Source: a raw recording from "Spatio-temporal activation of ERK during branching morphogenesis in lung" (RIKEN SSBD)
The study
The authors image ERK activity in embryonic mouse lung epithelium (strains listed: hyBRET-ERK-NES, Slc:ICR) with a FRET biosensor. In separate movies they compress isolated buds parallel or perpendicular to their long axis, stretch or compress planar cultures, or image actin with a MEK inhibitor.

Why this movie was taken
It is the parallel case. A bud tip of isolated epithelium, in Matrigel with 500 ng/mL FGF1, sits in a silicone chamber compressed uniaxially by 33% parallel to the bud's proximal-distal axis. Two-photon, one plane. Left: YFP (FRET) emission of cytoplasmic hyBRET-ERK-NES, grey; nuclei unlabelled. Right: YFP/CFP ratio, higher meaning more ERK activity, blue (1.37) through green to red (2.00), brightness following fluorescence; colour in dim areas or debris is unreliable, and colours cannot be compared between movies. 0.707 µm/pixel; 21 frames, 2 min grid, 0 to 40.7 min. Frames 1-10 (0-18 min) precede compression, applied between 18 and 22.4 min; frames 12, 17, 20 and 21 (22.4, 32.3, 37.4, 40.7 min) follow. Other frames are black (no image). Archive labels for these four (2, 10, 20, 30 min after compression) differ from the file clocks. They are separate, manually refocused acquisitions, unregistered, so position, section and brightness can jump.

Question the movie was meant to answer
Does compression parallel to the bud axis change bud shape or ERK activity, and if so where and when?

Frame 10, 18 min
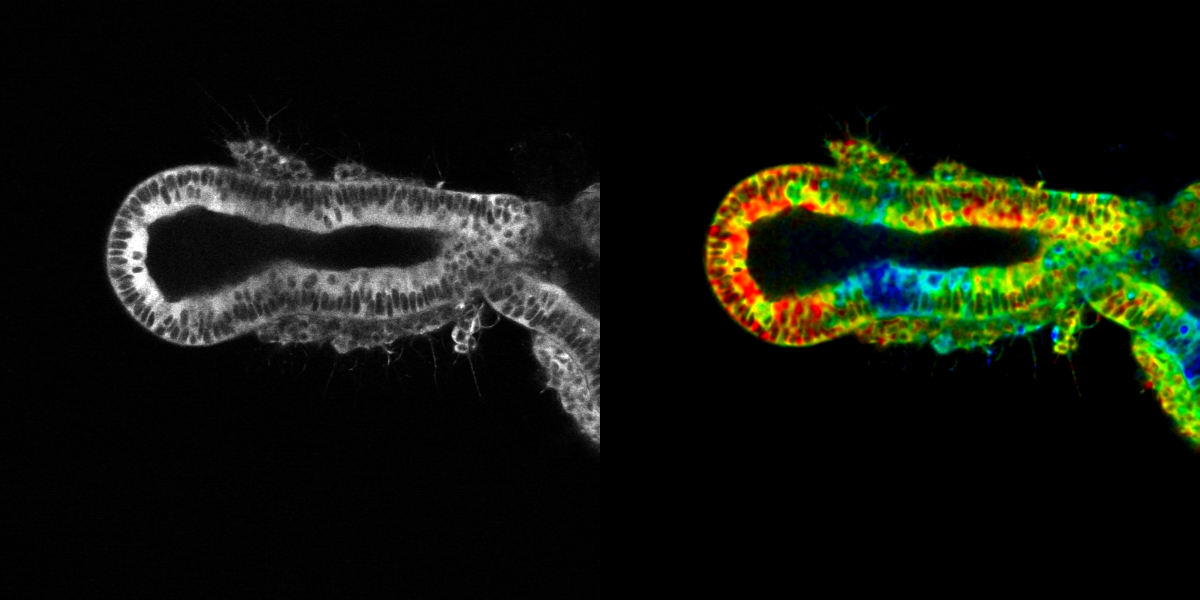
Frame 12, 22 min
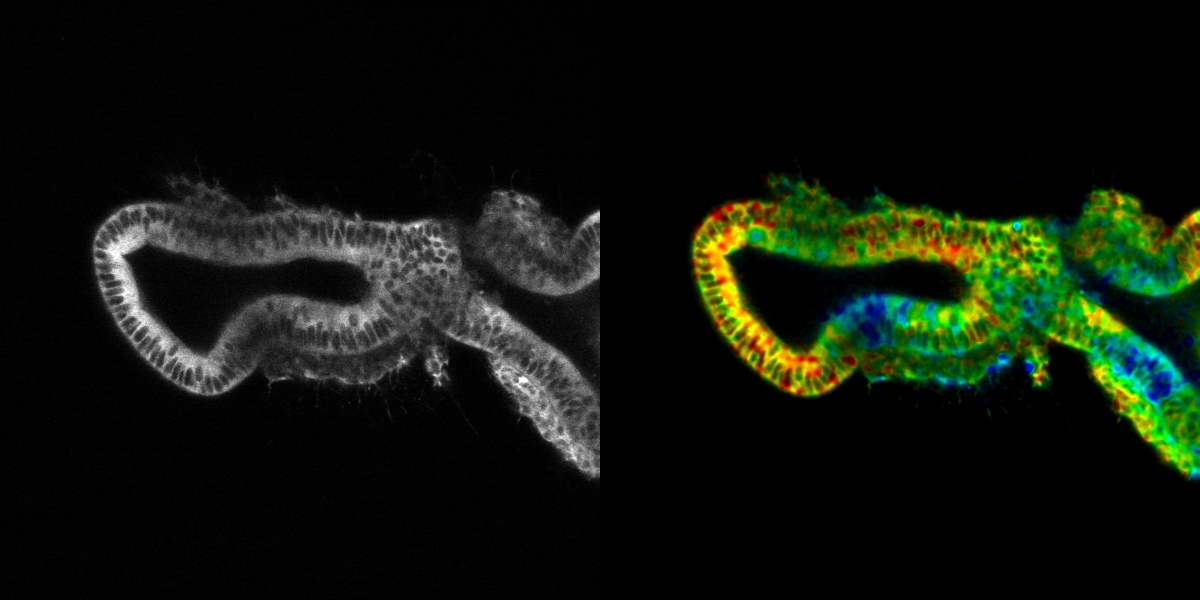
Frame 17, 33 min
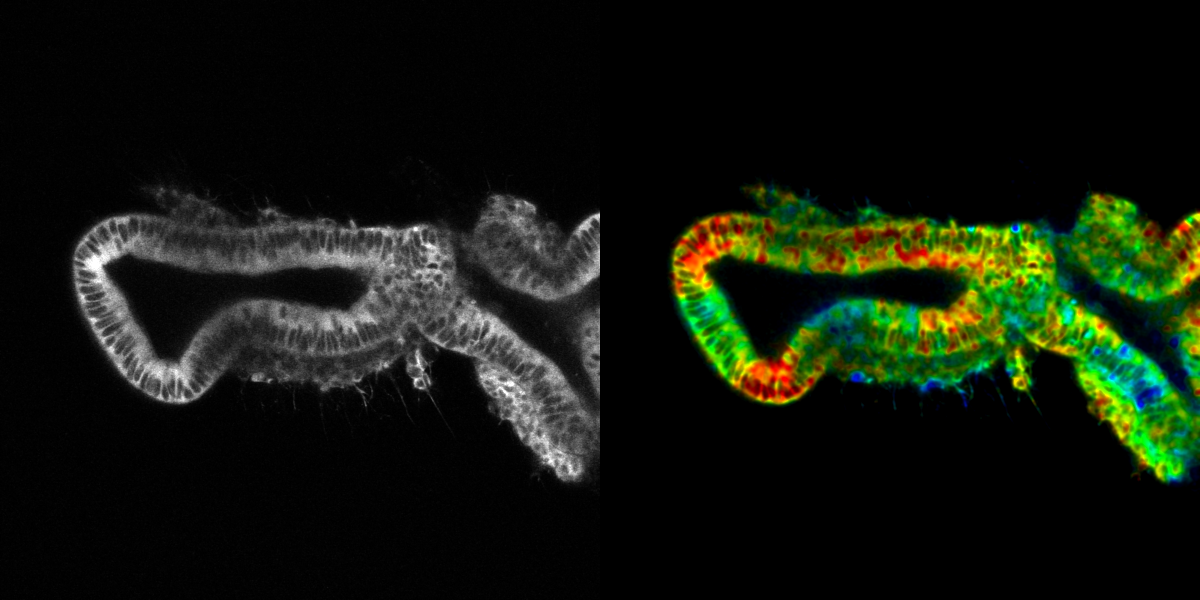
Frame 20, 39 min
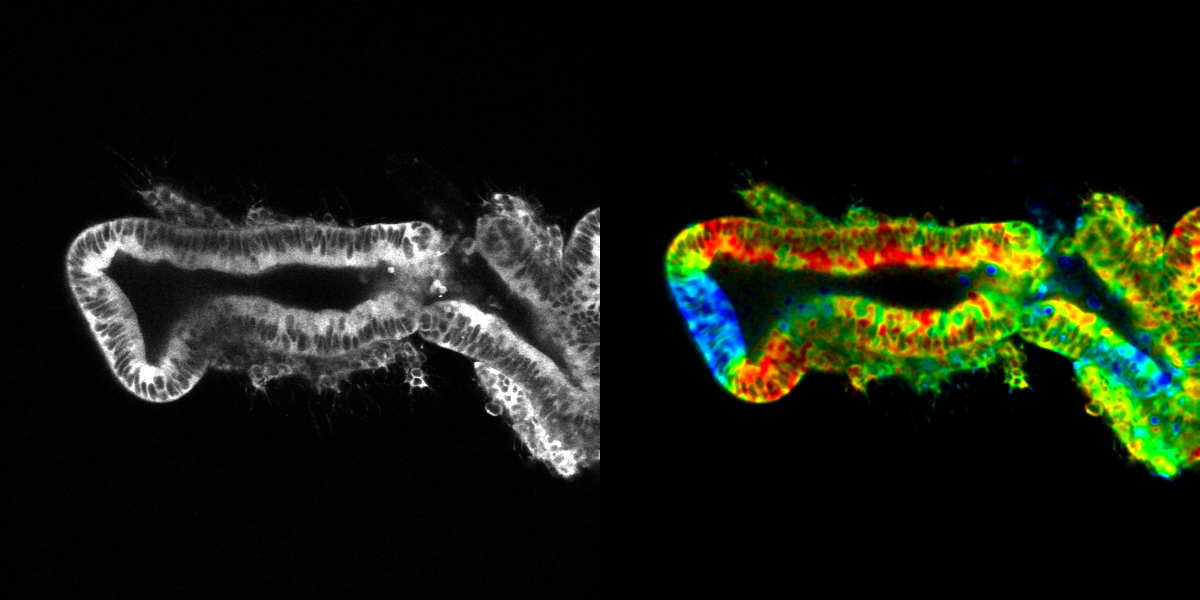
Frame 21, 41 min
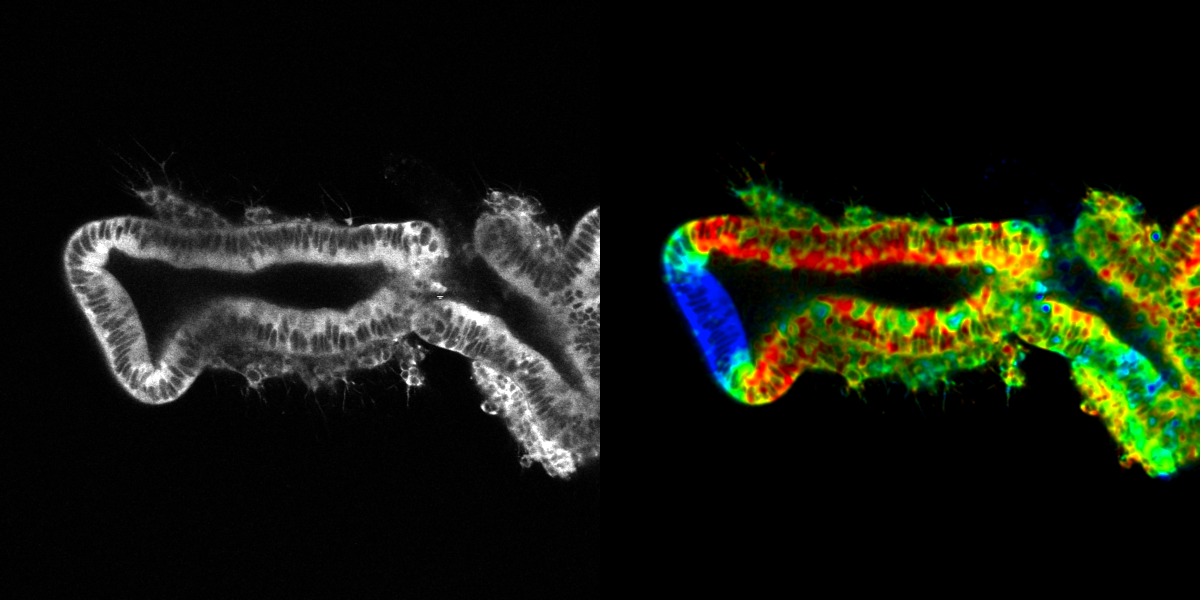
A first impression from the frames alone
Flattened tip face loses ERK activity locally, many minutes after the first bending. Seen: at 22 min the tip is already flattened but its ratio is only slightly lower and not face-specific. At 33 min the face is intermediate between high shoulders, at 39 min it is low, and at 41 min it is at the bottom of the scale. The stalk stays high under the same FGF1, and face fluorescence remains strong, so a global ligand loss or simple dimming does not fit. Established: ERK is higher at outward curvature in similar explants. Inference: ERK may follow continuing flattening or cell strain with a delay of minutes, so an event downstream of the shape change (receptor, adhesion or phosphatase) may set the timing. Low domains also occur without load, so an intrinsic event is not excluded.

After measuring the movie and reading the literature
Flattened lung bud tip gradually loses ERK signal
In one embryonic mouse lung bud squeezed end-on, the tip was already much flatter in the first image afterwards, but the growth signal ERK faded from that face only over the following 10-20 minutes, and at the end also fell at one of the two still-curved corners.

What cannot be tested comes first: there is one bud, no unloaded mock-handled control and no release of load, so load as the cause is inferred.

A lung bud tip grown in FGF1 has high ERK activity. Here it is squeezed along its axis and the round end becomes a flat face between two corners. The reader saw the face lose ERK late, and the pixels agree.

Before load the face ratio is 1.91 and its curvature 16.9 per mm. In the first image after load, curvature is 6.9 but the ratio is 1.85, like the corners (1.85, 1.88). Ten minutes later the face is 1.69 while the corners are at 1.92 and 1.96. It then reaches 1.43 and finally the display floor. No 40 um segment of the tip was below 1.81 in the pre-load frames sampled. The loss is equal through tissue depth and the stalk rises, so dimming or bulk ligand loss does not explain it. The images are single planes, smoothed and colour-coded: smoothing blurs edges, and clipping hides the final depth, but neither makes a 0.2-0.5 local fall.

The time order is seen: most flattening first, face-specific fall later. A separate signalling delay is not. Curvature continues to about zero and the epithelium thickens from 30 to 37.5 um. Tissue matching across 12->17 is little better than chance (14 of 34, null 10 of 27), though 20->21 matches well (25 of 27).

Curvature is not the whole rule. The straight stalk wall stays high. From frame 20 to 21, five of nine matched strongly curved patches fall by 0.21-0.25, all on the upper corner, whereas the lower corner does not. Whether this is spreading inactivation or general deepening is unresolved.

The main rival is an event unrelated to load. A stalk domain was equally low before load and changed slowly on average, but small spots changed as fast per minute as the face did. The perpendicular movie (0 of 1 repeats) has no local low face and no curvature correlation, and its tip-wide jumps show that image-to-image changes can be large.

The record has no paper text. The source is very probably Hirashima and Matsuda 2024, found only as a citation. As the file is named Fig3B, the face loss is very likely its intended result. The nearest paper opened, PMC11364422, reports a static curvature-ERK correlation in lung explants. What may be left is the time order and the upper-corner fall in this one bud.

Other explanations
1. Intrinsic or handling-related low-ERK event (20%). For: before load a lower-stalk domain is as low (ROI 1.375) and shrinks 4365 to 1839 um2 in 18 min; small spots anywhere in the bud change by up to 0.047/min between pre-load frames, as fast as the face at its fastest (0.26 in 5.1 min, 0.05/min); the perpendicular movie jumps tip-wide between images. Against: those spot changes are the single most extreme pixels and may include noise and debris; the stalk domain moved only +0.10 in 18 min (0.006/min) against 0.016 then 0.05/min for the face; no 40 um tip segment was below 1.81 in the pre-load frames sampled; the low domain sits exactly on the flattened face.
2. Other cells or section (7%). For: poor matching 12->17. Against: 25 of 27 patches match 20->21 and the ratio still falls; the face lies between the same two shoulders.
3. Bleaching, focus, shading (under 5%). Against: uniform with depth, same-edge shoulder high in frames 17 and 20, face YFP down only about 10-16% from 20 to 21. Raw CFP unavailable.
4. Strain or cell heightening rather than curvature as input: not separable; height rises 29.7 to 37.5 um as curvature falls.
5. Reduced local FGF1 access at the pressed face: not excluded, gel and ligand not imaged.

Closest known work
Nearest opened: PMC11364422 (passages read). ERK FRET in mesenchyme-free mouse lung epithelium correlates with 2D curvature, R2 0.41 at E12.5, 0.45 at E13.5, 0.003 at E14.5. Same: tissue and curvature link. Differs: static, FGF10, no imposed deformation. Left beyond it: the time order after an imposed shape change and the fall at one curved corner.
Hirashima & Matsuda 2024 Curr Biol (no PMC id found, not opened): probably these same data, so even the time order may be in print.
PMC12699178 (passages read): ureteric bud cell shape; cites the source paper; no ERK response to compression in the passages read.
PMC13001439 (passages read): raised membrane tension (PEG) lowers pERK in distal lung progenitors, linked to FGFR2 endocytosis; different stage and stimulus.
PMC5997707 (search abstract only): hyBRET biosensors.

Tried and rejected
Nuclear counts as crowding: peak finding loses overlapping nuclei, unusable. Tissue matching 12->17: failed, 14 of 34 against a null of 10 of 27. Curvature rule in the perpendicular movie: no correlation, with global ratio shifts. My first statement that the face changed nine times faster than unloaded tissue: narrowed, since it holds for the stalk ROI's average and not for the most extreme small spots. Shading, bleaching, global ligand loss: rejected. Frame 21 minimum: not measurable, clipped.

